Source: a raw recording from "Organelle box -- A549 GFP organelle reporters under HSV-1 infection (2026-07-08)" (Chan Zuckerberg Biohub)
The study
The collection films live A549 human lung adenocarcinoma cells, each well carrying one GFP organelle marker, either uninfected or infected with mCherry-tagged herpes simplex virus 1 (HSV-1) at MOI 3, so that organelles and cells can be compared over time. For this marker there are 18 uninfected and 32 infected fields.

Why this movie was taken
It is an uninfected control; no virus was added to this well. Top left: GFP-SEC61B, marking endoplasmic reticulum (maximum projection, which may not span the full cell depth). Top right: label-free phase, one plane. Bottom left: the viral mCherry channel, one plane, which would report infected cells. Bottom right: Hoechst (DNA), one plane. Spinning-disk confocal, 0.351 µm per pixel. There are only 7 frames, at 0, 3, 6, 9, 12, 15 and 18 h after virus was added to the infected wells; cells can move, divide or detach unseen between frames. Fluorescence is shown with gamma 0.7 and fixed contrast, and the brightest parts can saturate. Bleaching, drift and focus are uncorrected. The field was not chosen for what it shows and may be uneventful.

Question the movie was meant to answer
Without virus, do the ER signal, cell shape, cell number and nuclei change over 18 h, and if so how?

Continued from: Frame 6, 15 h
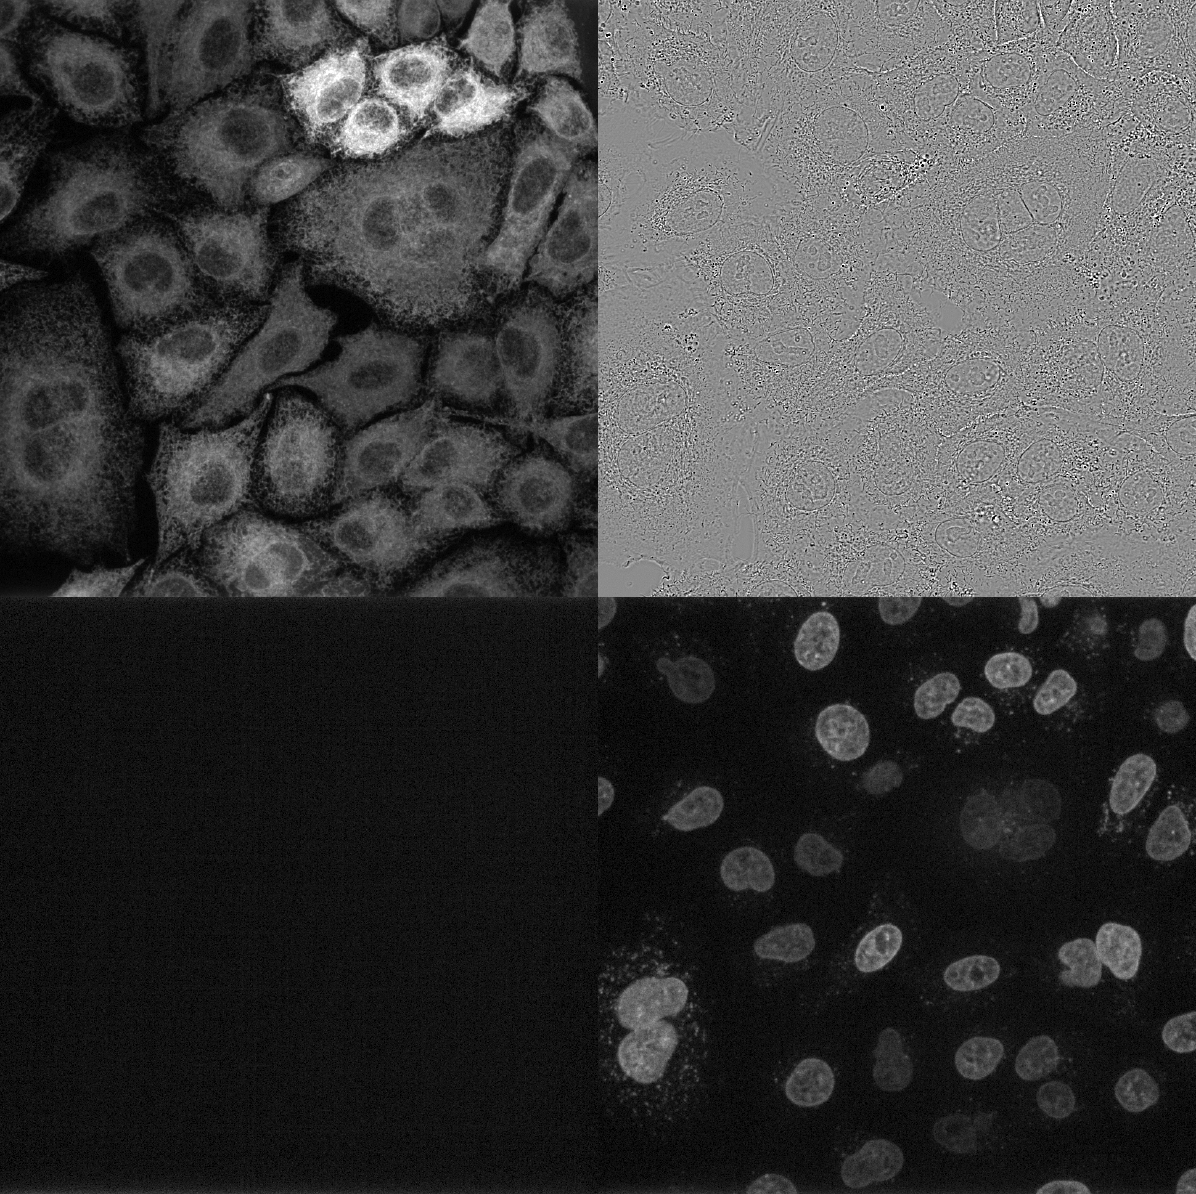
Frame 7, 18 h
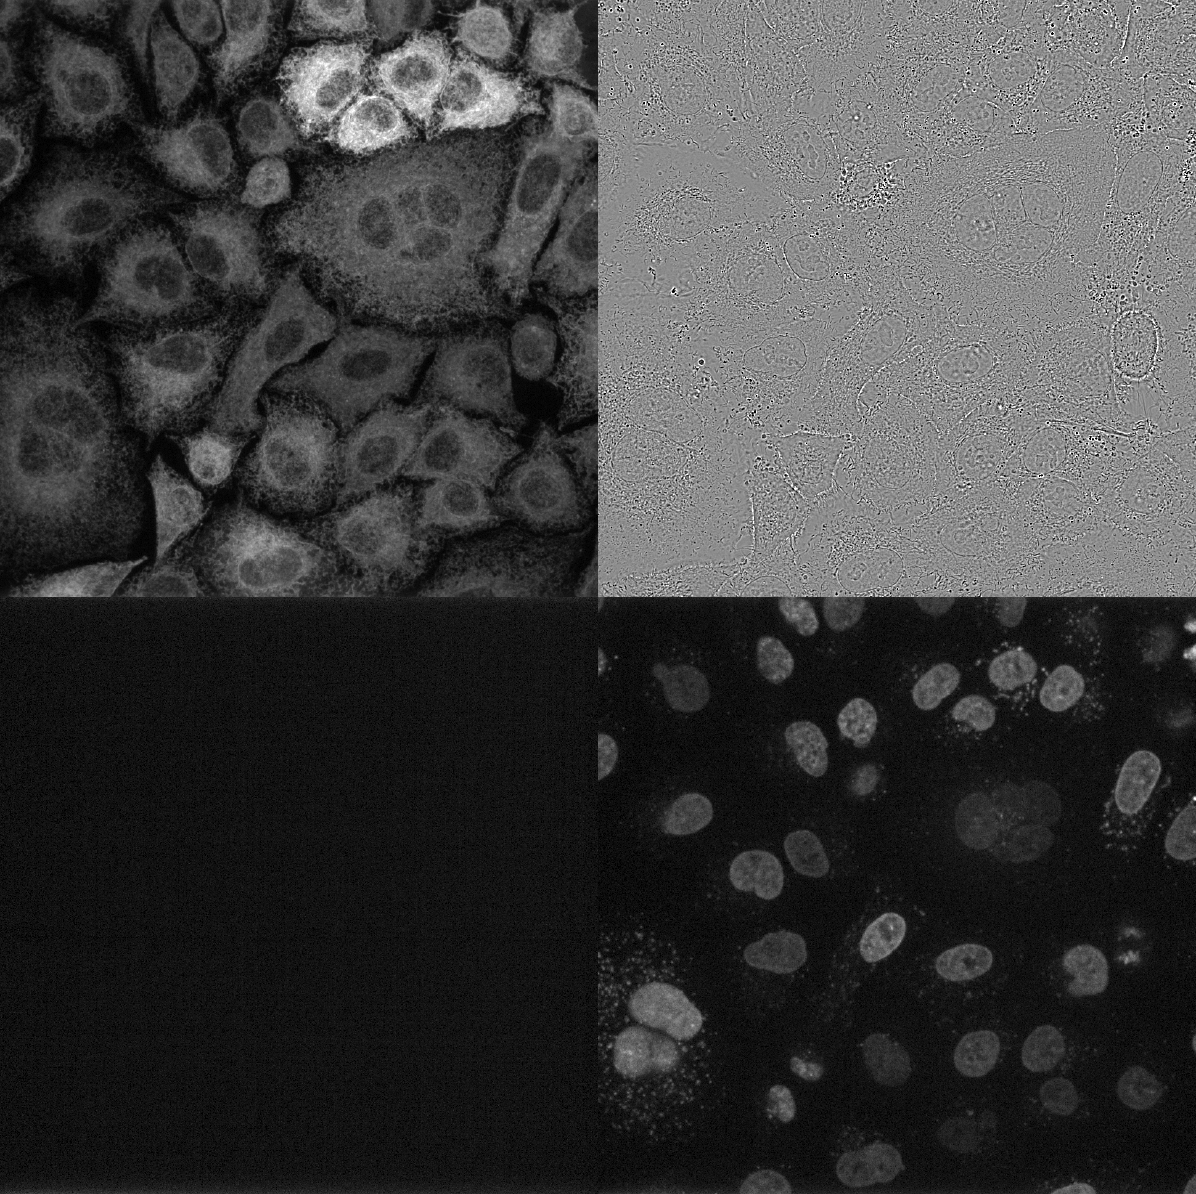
The uninfected cells re-enter a burst of division even as the monolayer closes. Near the top, two large-nucleated neighbours have each apparently given way to two cells with nuclei of roughly half to two-thirds the area. At lower left, one spread cell has become two small cells with compact nuclei, one still round. Two more cells are dividing now: at right, a rounded cell holds two separated, condensed DNA plates, placing it in anaphase or telophase, and at the upper right edge another condensed pair, cut by the frame, stands where a single interphase nucleus lay. The first has opened a gap as it rounded, with retraction fibres spanning it. Such clustering may be chance or partly shared timing.

A small granular cell beside the multinucleate one has drawn in its tapered end and rounded, as it was at 0 h; without condensed chromosomes this is not clearly mitotic.

The multinucleate cell shows at least four nuclear profiles separated by SEC61B-bright membrane, and with its neighbours has sealed the central gap. The waisted nucleus looks oval again, within one Hoechst plane, while the binucleate cell remains undivided.

Over 18 h, uninfected cells thus gained numbers and filled space, retained perinuclear, reticular ER, rounded mainly for mitosis, and kept some irregular nuclei, with mCherry empty throughout.

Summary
These uninfected A549 cells act as a growing, crawling epithelial population that cycles while it fills free dish. SEC61B shows an ER dense around the nucleus and thinning into a network toward the edge. At 0 h one cell was in mitosis, two ER-bright neighbours held compact DNA, and two broad cells already held two and about four nuclei. By 3 h the compact DNA had decondensed, and a lower cell was in probable anaphase. By 6 h its likely daughters had SEC61B-outlined nuclei and had respread. At 9 h three more probable divisions had occurred, one turning the ER-bright group from three cells into four. From 9 to 15 h migration and spreading dominated, and the central gap shrank to a sliver as the multinucleate cell and its neighbours extended into it with reticular ER. At 18 h division resumed, with three probable new daughter pairs and two cells holding separated condensed DNA, one cut by the field edge. Cells rounded for mitosis and then flattened again, while the large binucleate and multinucleate cells stayed undivided. The viral mCherry channel stayed empty.

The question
The movie answers it partly. ER organisation is retained from 0 to 18 h, although the network extends as cells spread and compacts as they round. Intensity trends are not reliable, because bleaching and cell thickness also affect them. Shapes shift from isolated, spindly or spiky (0 h) to mostly flat polygons in a nearly closed layer (15–18 h): area without SEC61B signal falls from about 45% to 5%. In one infected field of the collection, by contrast, mCherry rises, cells round and open area grows from about 25% to 38%. Cell number rises: visible nuclear profiles go from about 35 to about 47, with probable divisions at 3, 6, 9 and 18 h, although cells also cross the field edge. Nuclei condense, separate and re-expand, and some stay notched, budded or multiple. Dimmer Hoechst may reflect bleaching or dye dilution. Three-hour gaps hide lineages and deaths, and one field cannot establish rates.

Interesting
First, the multinucleate cell, with about four nuclear profiles from 0 h onward, and the binucleate cell both spread widely without dividing. They may be arrested: in A549 cells, blocked cytokinesis can activate p53 through the PIDDosome and p21 (PMC5287111), but fibroblasts made tetraploid gently kept cycling (PMC554097). Their persistence is clear; arrest is a guess, since 18 h is shorter than many cell cycles. FUCCI reporters, EdU and p21 staining over several days would test it.

Second, the paired nuclei of the binucleate cell swing from side by side (6–9 h) to stacked (15 h) as the cell expands, about 50° of it between 9 and 12 h, and go slightly further by 18 h. The movement is clear. Microtubule motors or LINC-complex coupling may turn the nuclei; low-dose nocodazole or dominant-negative KASH, imaged every few minutes, could separate these.

Third, notches, a bud and micronucleus-like bodies in two different cells persist for hours, while one dim nucleus, lobed or waisted from 3 to 15 h, appears oval at 18 h. The bud, clear by 12 h, belongs to the cell occupying the place of the 0 h mitotic cell, so it may be inherited from that division. Some deformations may be elastic and others the result of faulty mitosis. I am moderately sure, since a single Hoechst plane can cut a nucleus misleadingly. Z-stacks with lamin and H2B reporters, plus actomyosin inhibition, would distinguish them.

